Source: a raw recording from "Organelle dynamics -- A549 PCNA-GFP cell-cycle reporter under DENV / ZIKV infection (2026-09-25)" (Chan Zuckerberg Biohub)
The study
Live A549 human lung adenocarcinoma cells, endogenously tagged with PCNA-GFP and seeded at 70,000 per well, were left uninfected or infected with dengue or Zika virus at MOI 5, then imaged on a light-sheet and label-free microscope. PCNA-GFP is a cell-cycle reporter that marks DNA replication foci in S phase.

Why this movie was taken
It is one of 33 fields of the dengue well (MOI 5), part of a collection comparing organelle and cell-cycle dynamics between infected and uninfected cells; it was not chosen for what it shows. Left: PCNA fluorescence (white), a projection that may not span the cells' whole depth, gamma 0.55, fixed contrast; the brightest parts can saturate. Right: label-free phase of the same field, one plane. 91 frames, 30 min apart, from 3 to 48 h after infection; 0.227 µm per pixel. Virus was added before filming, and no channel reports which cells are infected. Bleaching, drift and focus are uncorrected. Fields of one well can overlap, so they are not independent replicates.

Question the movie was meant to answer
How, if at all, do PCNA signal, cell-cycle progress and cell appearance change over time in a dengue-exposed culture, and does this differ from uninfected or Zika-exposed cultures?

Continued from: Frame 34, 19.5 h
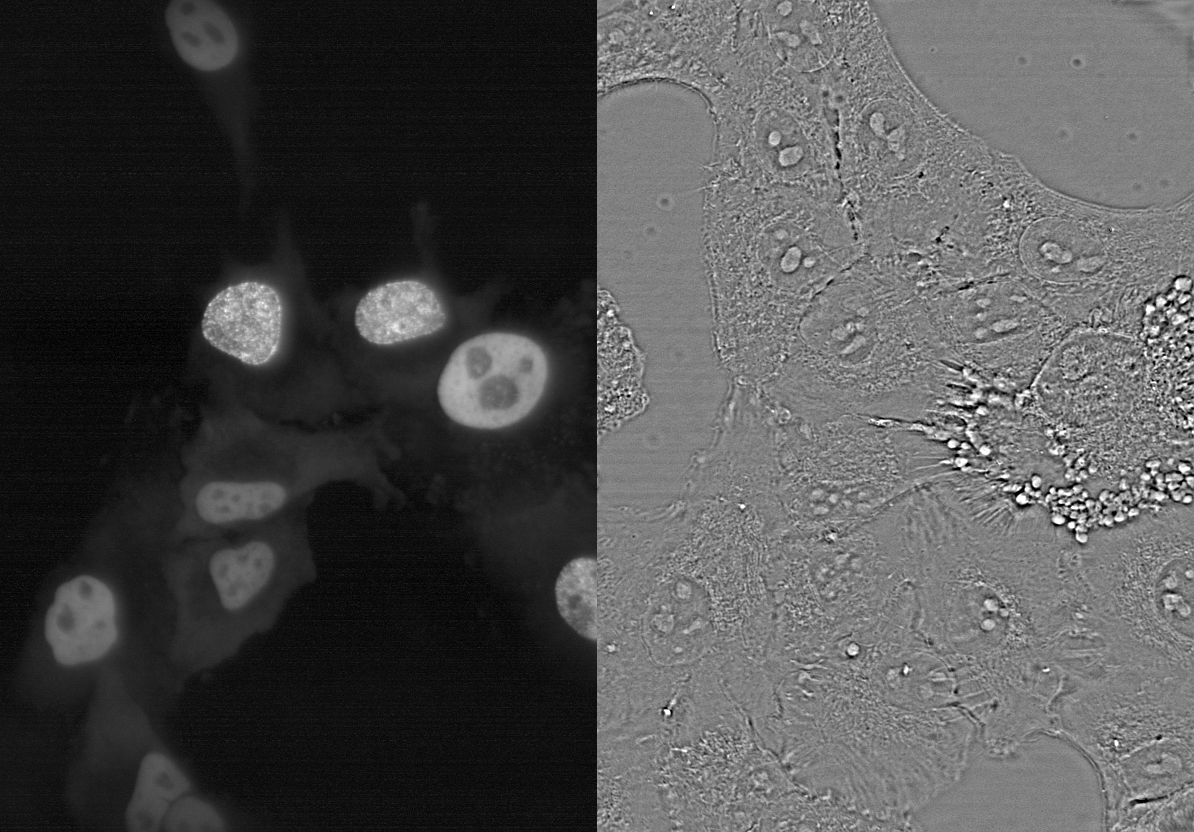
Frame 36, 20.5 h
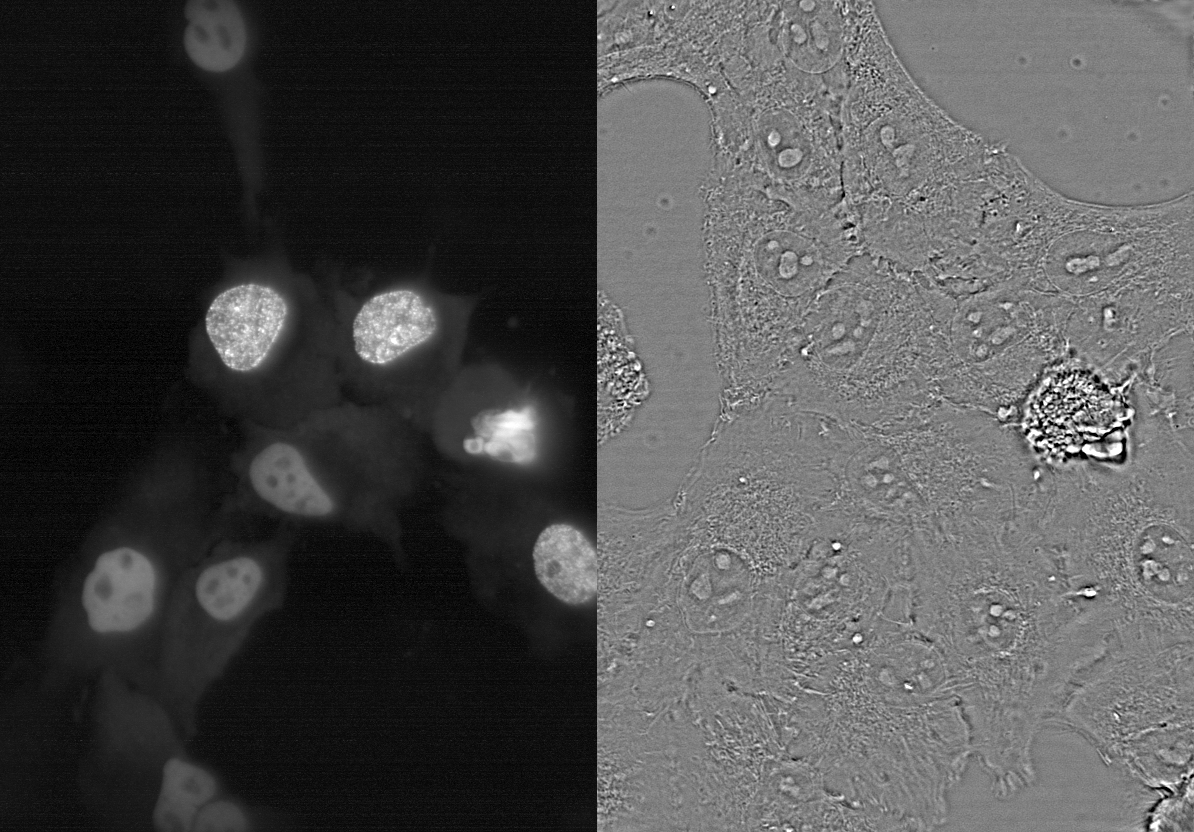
The cell with the largest nucleus is dying, probably by apoptosis, which settles the question left by its blebbing. By 20.0 h it has collapsed into a crumpled, bleb-covered mass and its nucleus has shrunk and folded, still with a nucleolar gap. By 20.5 h the cell is a compact, refractile ball, with PCNA packed into a small, lobed nucleus pressed to one side and only faint signal in the cytoplasm. Mitosis would have released the clamp and left a plate excluding it, so this is nuclear condensation, probably driven by caspases. The brightening reflects compaction rather than new PCNA. Collapse took about 1–1.5 h, after at least 16 h without visible foci or division. Dengue, a prolonged G1 or G2 arrest, or unrelated stress could be responsible.

Neighbours stay spread and keep cycling. The newest daughters remain smooth, in G1. The older pair keep replicating, with more rim and perinucleolar foci, hinting at mid S after about 8–9 h.

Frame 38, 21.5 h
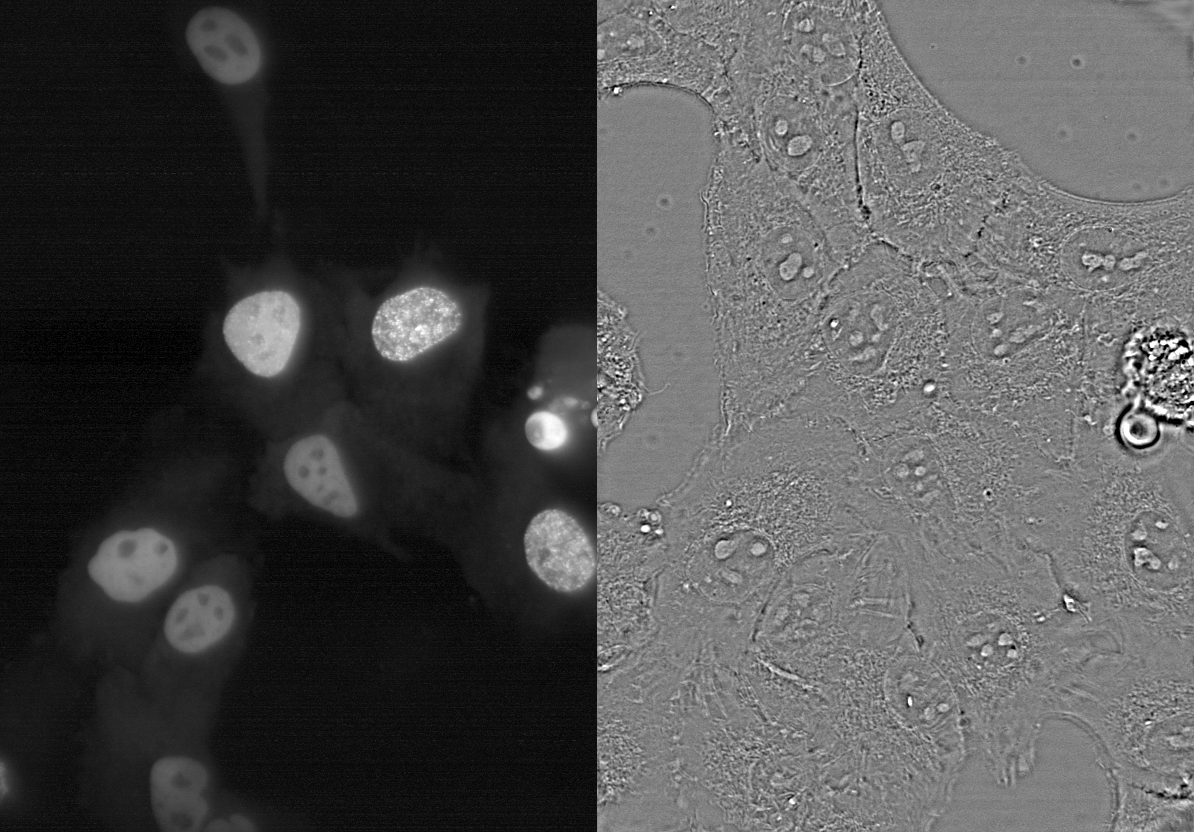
One of the older daughters loses its visible replication foci while its sister keeps hers. The daughter farther from the dying cell, second to start, carries dense foci at 20.5 h, but by 21.0 h most are gone, and by 21.5 h its nucleus is nearly smooth with a few specks at the rim. Its total nuclear PCNA holds within about 5%, so clamp has probably shifted from chromatin into the soluble pool rather than been lost. Its sister's foci stay sharp, so general blur is unlikely, although focal depth within this one nucleus could contribute. Completion into G2 would be early: this nucleus has replicated for only about 8.5 h, against 14–15 h in uninfected cells filmed alongside, and unlike its mother it showed no coarse late pattern. A pause, with forks stalling or firing in waves, is as plausible; mitosis within a few hours would favour completion. The sister started earlier yet still replicates.

The dying cell's nucleus breaks into a bright round body and smaller fragments, strengthening apoptosis. Faint PCNA still fills its rounded cytoplasm, so its membrane is probably not yet ruptured. The newest daughters remain smooth, as in G1, and the right-edge nucleus keeps replicating.

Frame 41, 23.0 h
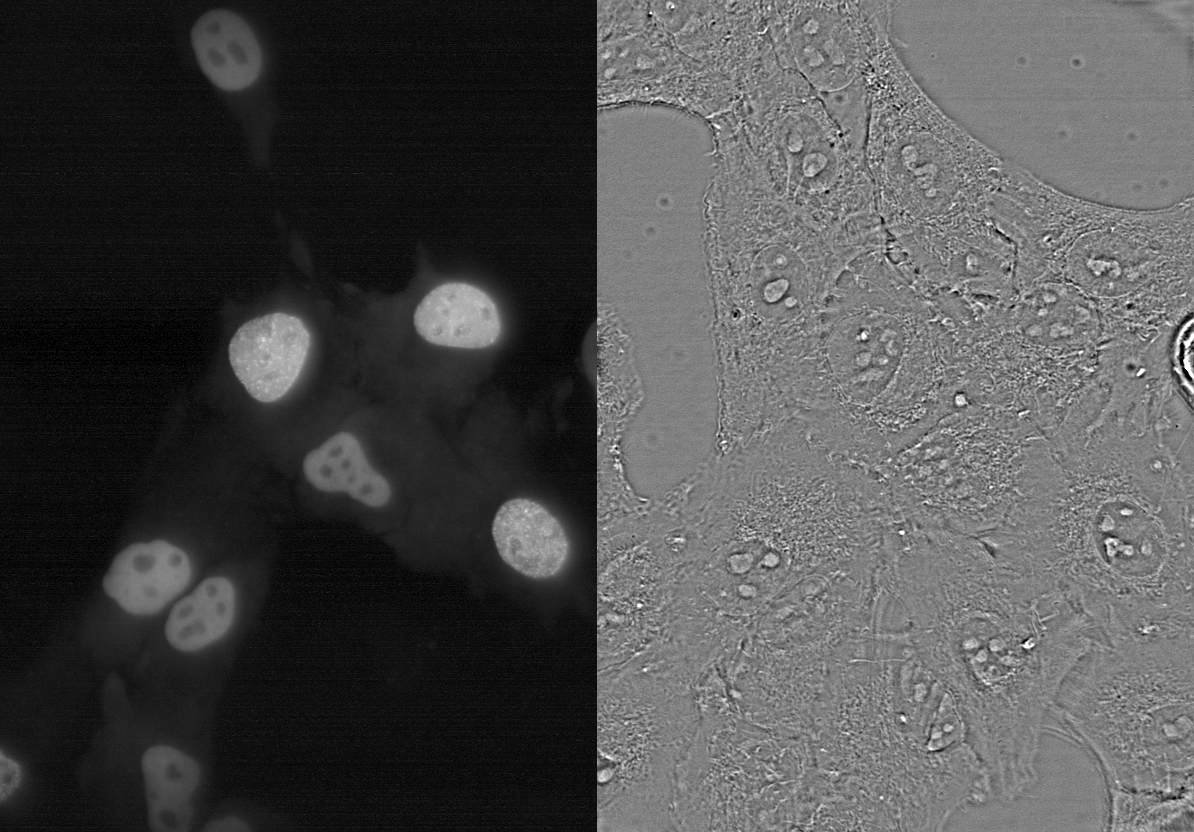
The older daughters' PCNA foci prove reversible, so losing them does not by itself mark the end of S phase. The daughter that lost them is still smooth at 22.0 h, but dense foci refill its nucleus at 22.5 h and only partly fade by 23.0 h. Meanwhile its sister goes from many foci at 22.0 h to near-smooth nucleoplasm with a few specks at 22.5–23.0 h. Clamps probably unloaded and reloaded as clusters of forks finished and others fired, or forks briefly stalled. The S-phase nuclei tracked in uninfected fields kept their foci without such gaps, but they are few, and changing focal depth within each nucleus could also contribute. The sister's loss, about 11 h into S, cannot yet be called G2; lasting smoothness followed by mitosis would decide.

The newest daughters' nuclei stay smooth, so their G1 has already outlasted the older pair's 3–4 h, though uninfected cells can take up to about 11 h. One of them, now the central nucleus, becomes notched and lobed without condensing, suggesting mechanical deformation rather than apoptosis. The right-edge cell keeps replicating, and the rounded dying cell drifts to the field edge.

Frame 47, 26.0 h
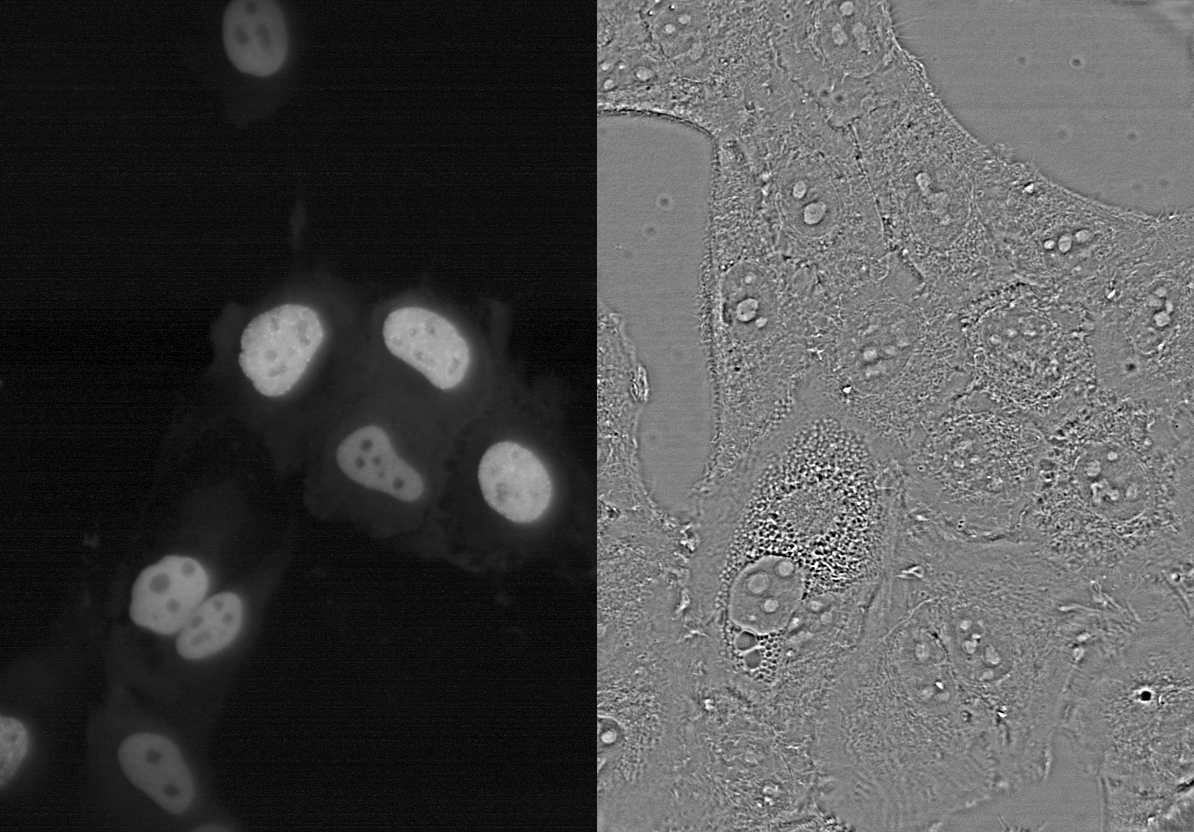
The cell that crawled in earlier, now lying against one of the newest daughters, rapidly vacuolates. Its cytoplasm is merely granular at 24.5 h, but distinct vesicles appear by 25.0 h and crowd around a clear zone beside the nucleus by 26.0 h, with larger vacuoles opposite. PCNA stays smooth and nuclear, with open nucleolar gaps and no condensation, so this differs from the earlier apoptosis. Swollen ER or endosomes are likelier than lipid droplets, but phase cannot decide. Flaviviruses remodel ER, and Zika drives ER-derived, paraptosis-like vacuolation in other cells (PMC6971992); dengue is plausible here but unproven.

The older daughter that had regained foci gathers PCNA into coarse, bright clusters by 24.0–24.5 h, the late-S pattern missed before, then loses most by 25.5–26.0 h, probably entering G2 after about 13 h of replication. Its sister stays smooth for 3.5 h, longer than their mother's G2 but within the 2–5 h of uninfected cells. The right-edge nucleus loses and regains foci, which focal depth could explain.

A PCNA-negative cell beside the upper gap draws in on retraction fibres at 24.0 h, and two nucleolated nuclei lie there by 25.0–25.5 h, so it probably divided.

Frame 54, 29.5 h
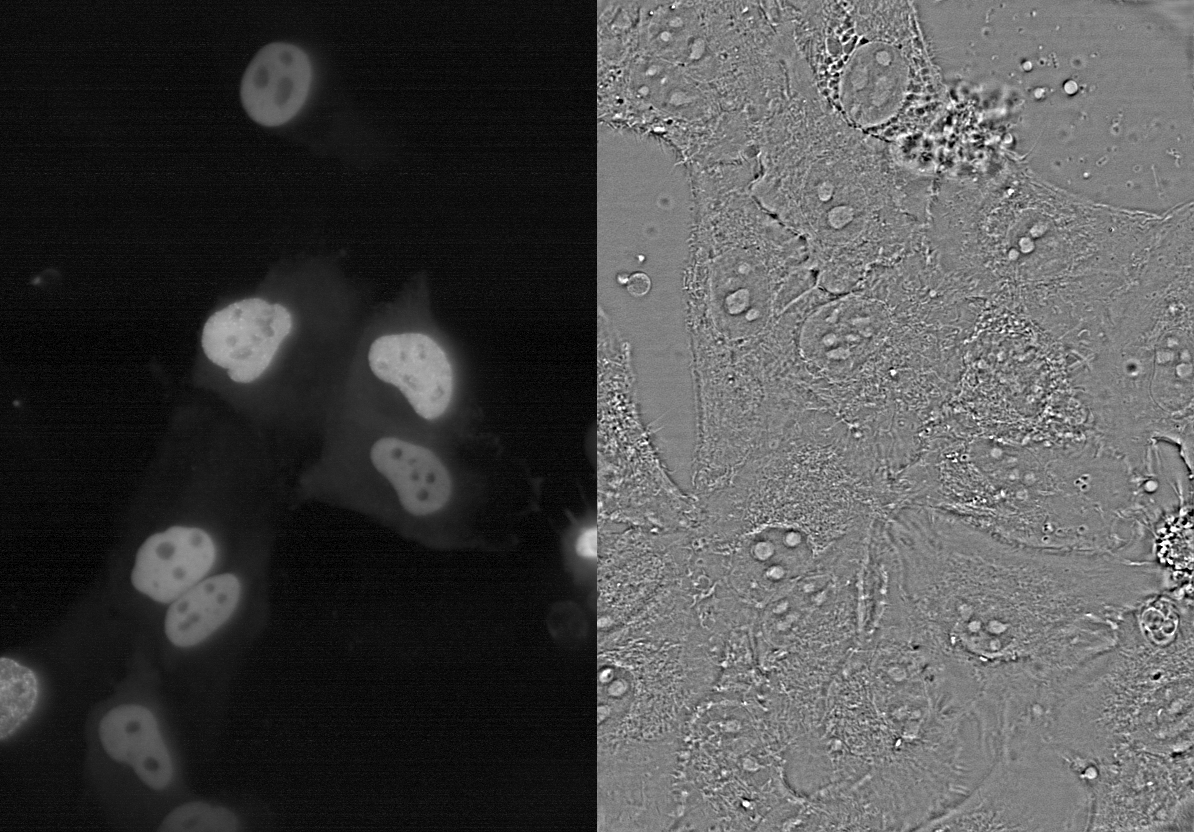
Vacuolation proves reversible in one cell but comes before collapse in another. The cell of the adjoining pair clears most vesicles by 27.0–28.0 h while its nucleus stays smooth, so its swelling was transient stress rather than commitment to death. The right-edge cell then develops large vacuoles, which by 28.5 h form a honeycomb around an intact nucleus. At 29.0 h it contracts and blebs, its nucleus shrinking and brightening, and by 29.5 h only a compact remnant and a vesicle-filled body lie at the edge. The abrupt end resembles apoptosis. Fluid accumulation in ER or endosomes probably came first, but its link to death is unproven. The uppermost PCNA-positive cell also vacuolates from about 28.5 h, beside a PCNA-negative blebbed mass of uncertain origin. Recurrence fits virus-induced stress but does not show infection.

The older daughters remain largely smooth and undivided, favouring prolonged G2. The central nucleus bends and relengthens without condensing, supporting mechanical deformation.

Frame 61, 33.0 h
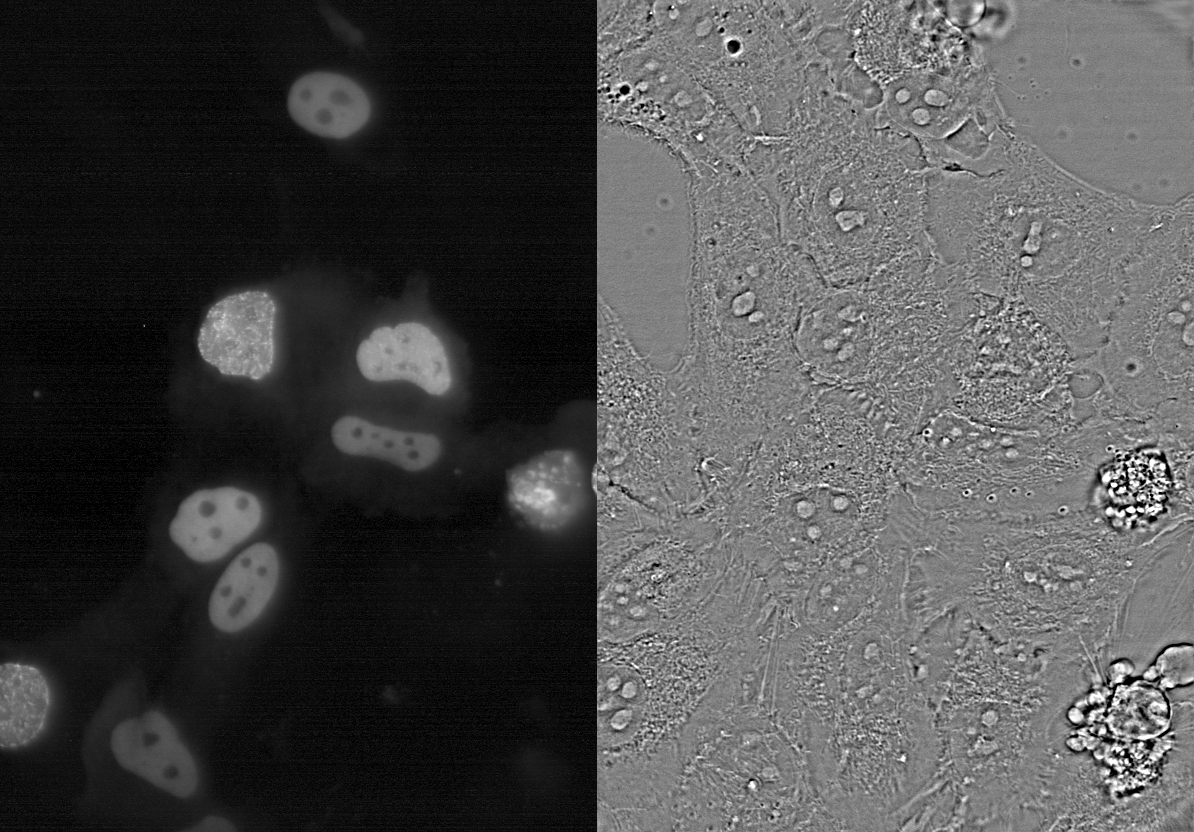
The left-hand of the two brightest nuclei, an older daughter that passed through coarse late S at 24.0–24.5 h, refills with PCNA foci without having divided. It has been smooth since about 26.0 h and is only faintly speckled at 32.5 h, but by 33.0 h foci fill it while its total PCNA is unchanged. Soluble clamp has therefore probably been loaded back onto chromatin. Since its G2 has already outlasted the 2–5 h of uninfected cells, re-replication or repair is more likely than an ordinary S phase; a focal shift could add to the abruptness. Its sister, the other bright nucleus, stays smooth and undivided after more than 10 h, which supports a stalled G2.

The uppermost PCNA-positive cell survives severe vacuolation. Its fine honeycomb coarsens into fewer, much larger vacuoles by 31.0–32.0 h, and only a few remain by 33.0 h. The vacuoles probably fused, then emptied or shrank. Its nucleus rounds but stays smooth with clear nucleolar gaps, so vacuolation does not commit a cell to death.

The collapsed right-edge cell keeps clumped and diffuse PCNA for hours, arguing against early rupture. A PCNA-poor blebbed cell appears at lower right by 33.0 h, collapsed there or drifted in. The left-edge nucleus keeps fine foci, so replication continues amid death; infection remains unproven.

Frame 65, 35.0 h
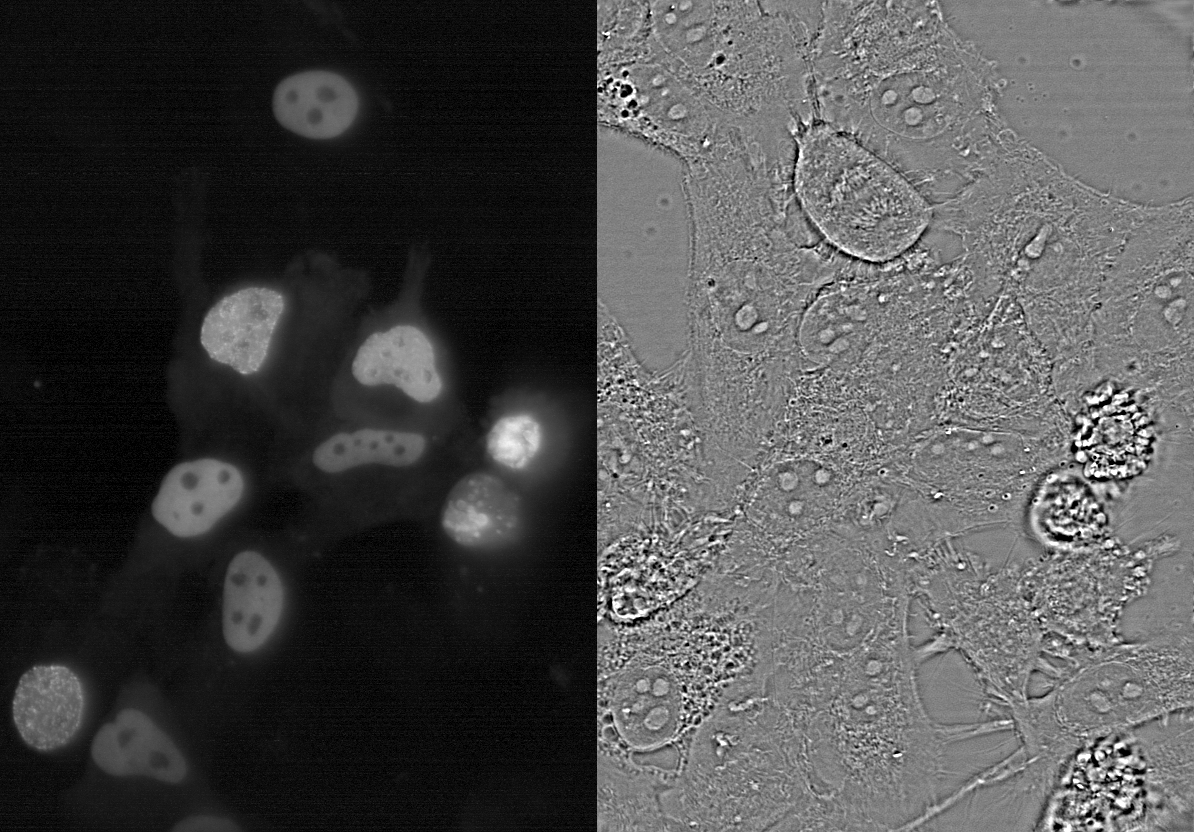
Division continues in this dengue-exposed culture alongside death and vacuolation. A cell with almost no PCNA signal, flat with nucleoli at 33.5 h, is rounded on retraction fibres by 34.0 h, cleaves into two lobes by 34.5 h and is respreading as daughters by 35.0 h. Higher up, another PCNA-negative cell loses its nucleoli by 34.5 h and rounds around banded internal material by 35.0 h, probably condensed chromosomes, so it too is in mitosis. This adds to the evidence that such cells are cycling and probably untagged.

The older daughter that refilled with foci keeps many, so a brief focal jump is unlikely. Its interior foci thin while the rim stays marked and diffuse clamp recovers, and they are weaker than in its own S phase, which suits limited re-replication or repair in an undivided cell. The left-edge cell vacuolates heavily by 34.0–34.5 h, then partly clears while its fine foci persist, so this stress need not halt replication. Its PCNA-negative neighbour contracts, perhaps collapsing. A condensed, PCNA-bright dead cell drifts in beside the earlier one; when it died is unseen.

